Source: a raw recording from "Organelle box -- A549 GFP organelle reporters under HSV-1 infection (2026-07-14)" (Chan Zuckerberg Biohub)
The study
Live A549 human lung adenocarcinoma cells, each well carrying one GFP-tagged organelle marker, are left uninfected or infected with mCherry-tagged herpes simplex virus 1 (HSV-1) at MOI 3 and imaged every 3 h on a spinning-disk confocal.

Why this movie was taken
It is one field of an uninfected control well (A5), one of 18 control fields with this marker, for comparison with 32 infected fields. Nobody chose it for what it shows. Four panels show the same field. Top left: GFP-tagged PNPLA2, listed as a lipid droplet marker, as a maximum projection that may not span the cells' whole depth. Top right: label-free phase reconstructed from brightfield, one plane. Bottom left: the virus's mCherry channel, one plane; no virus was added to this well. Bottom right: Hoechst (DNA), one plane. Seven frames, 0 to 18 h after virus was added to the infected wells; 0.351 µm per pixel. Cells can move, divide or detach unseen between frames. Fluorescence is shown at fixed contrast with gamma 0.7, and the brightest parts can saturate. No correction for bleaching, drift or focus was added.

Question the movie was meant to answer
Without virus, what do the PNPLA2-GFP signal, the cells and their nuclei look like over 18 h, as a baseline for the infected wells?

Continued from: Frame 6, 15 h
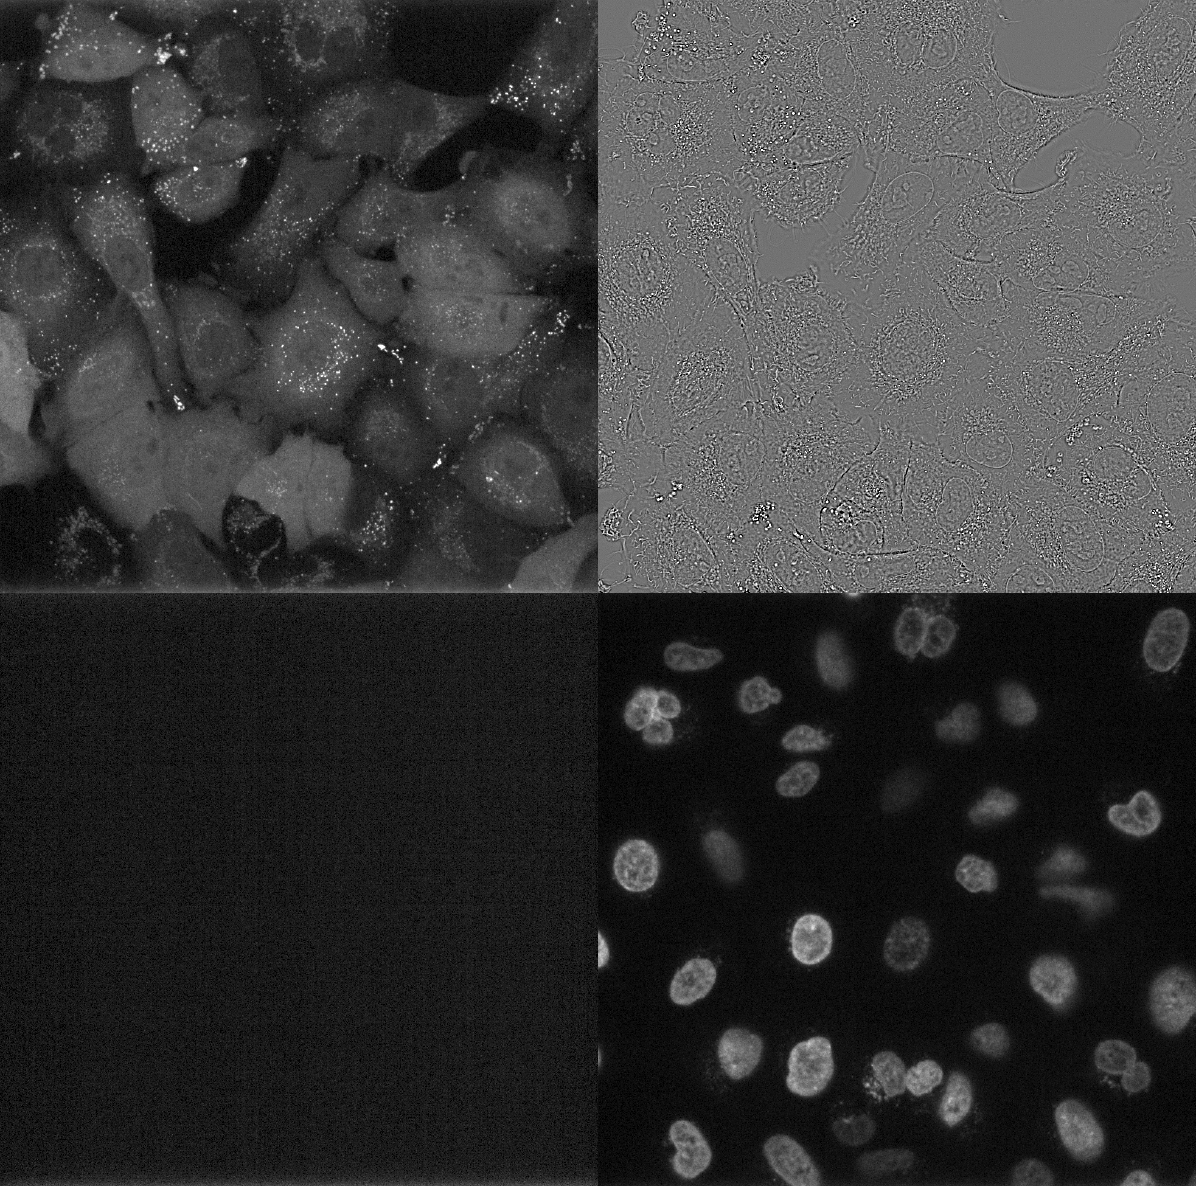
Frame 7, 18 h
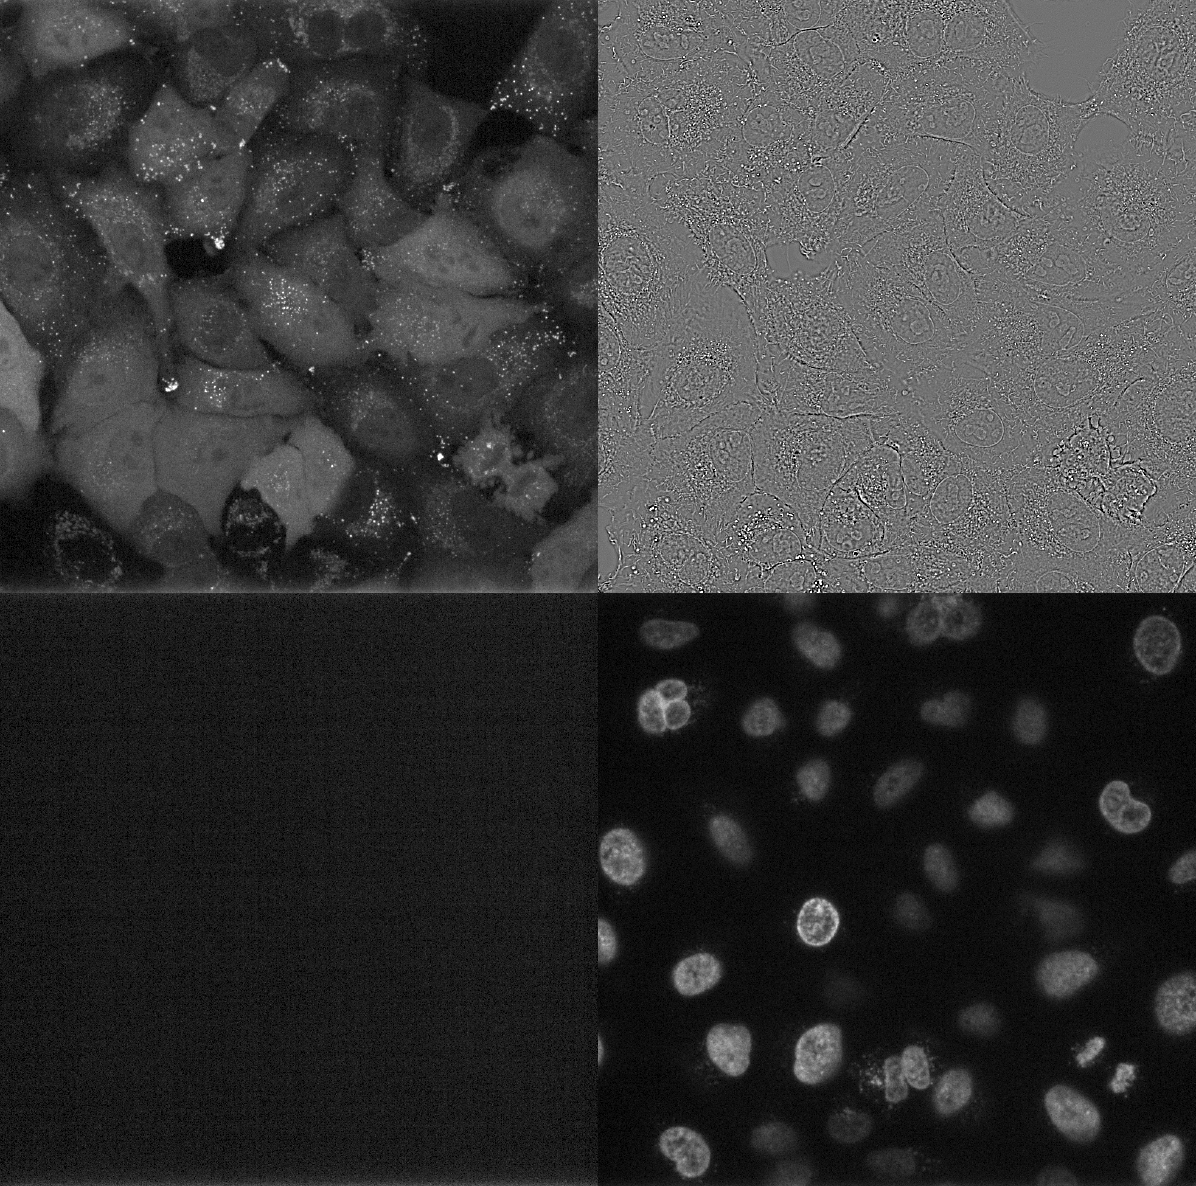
One cell is now caught in the act of dividing, the first mitosis seen directly here. At the lower right, the cell with the paired, bilobed-looking nucleus has resolved its chromatin into two compact, nearly equal Hoechst masses, one in each half of a cell pinched deeply between them and blebbing at its edges. This fits late anaphase or telophase with an advanced furrow; apoptotic fragmentation is less likely given the equal masses. Its PNPLA2-GFP puncta persist in about the same number as at 15 h, but their perinuclear cluster has split: both halves carry some, with the brightest near one chromatin mass. Droplets, if that is what they are, are thus being shared out during division rather than dissolved.

The central cell probably also divided: two dim nuclei flank its former position. Puncta from its ring now appear in both apparent daughters, about 50 in the upper and 30 in the lower, mostly clustered beside the nucleus. The bright cell's right daughter, poor in puncta at first, now holds some puncta and Hoechst specks too, so its early imbalance has eased.

Migration and division have nearly closed the central gap. The left nucleus remains multilobed. With viral mCherry still absent, cycling, motility and variable puncta all belong to the uninfected baseline.

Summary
These A549 cells store fatty acids in lipid droplets, and PNPLA2 starts their release. The GFP tag shows where the lipase sits, in puncta (probably droplets) or a diffuse, partly ER-like pool, but not its activity.

At 0 h the cells lay in patches with open gaps, ruffles at free edges and many bright puncta. By 3 h they were migrating and respreading, and the brightest puncta had roughly halved in number (about 580 to 270). Their number then held until 12 h and fell again to about 150 by 18 h, while the median diffuse signal fell by about a quarter overall, mostly by 6 h. One cell had divided by 6 h, with its daughters still bridged; by 9 h they had separated. About eight further divisions were inferred from paired small nuclei: one by 9 h, three by 12 h, three by 15 h and one by 18 h. Late anaphase or telophase was caught at 18 h. Visible nuclei rose from roughly 34 to about 45, helped by focus and movement into the field; cell cover rose from about 65% to 92%, and the central gap nearly closed. Within the overall decline, cells differed: the angular cell's puncta dwindled from 0 to 9 h, the central cell kept most of its puncta and drew them around its nucleus by 12–15 h, its right neighbour lost most between 12 and 15 h, and dividing cells shared theirs between daughters.

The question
Uninfected cells stay attached, motile and cycling. Their PNPLA2-GFP varies widely between neighbours, and bright puncta become scarcer, most steeply in the first 3 h. Two other uninfected fields, one in this well and one in another, also lose bright puncta, so such a decline alone cannot be assigned to HSV-1. Even dimming does not account for the first drop; lipolysis, lipase redistribution, imaging depth and some bleaching remain possible causes. Most nuclei look oval, but lobed nuclei, paired nuclei and cytoplasmic Hoechst specks also belong to the baseline. No viral mCherry signal appears, apart from weak, probably autofluorescent debris at 3 h. In one infected field viewed for comparison, cells instead retract and round, cover falls, many nuclei become hollow in Hoechst and mCherry rises; those changes separate infection from this baseline better than puncta number does.

The movie answers partly. The 6–18 h frames show cells and nuclei well; many 0 h nuclei are blurred. One field and 3 h gaps cannot give typical rates, and no droplet dye confirms the puncta.

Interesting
1. Abnormal nuclei do not necessarily block division. The cell with the paired, bilobed-looking nucleus reaches apparent telophase at 18 h, and the budded cell probably divided by 15 h; the multilobed left nucleus, already lobed when it enters at the field edge at 6 h, persists undivided. In other p53-compromised cells, multinucleation blocked proliferation whereas other nuclear atypia did not (PMC8035210). Chromosome missegregation or a weak lamina could explain the shapes. Confidence is fairly high for persistence, low for cause. Test with H2B and lamin imaging every few minutes, plus centromere counts.

2. Organelle inheritance may start uneven and even out. The bright lower cell's puncta and Hoechst specks lie mainly with one daughter at 12 h, but both daughters hold some by 18 h; the central cell's puncta reach both apparent daughters, and the telophase cell carries puncta in both halves. Confidence is low to moderate, because depth and overlap matter. Test with full z-stacks through mitosis, using droplet and lysosome dyes.

3. Diffuse GFP is about as bright over the nucleus as around it in some cells, while the upper binucleate cell's nuclei are dark at 6 h. Cleaved GFP could enter nuclei, or the projection may add overlying cytoplasm. Confidence is low. Test with single-plane confocal imaging and an anti-GFP blot.

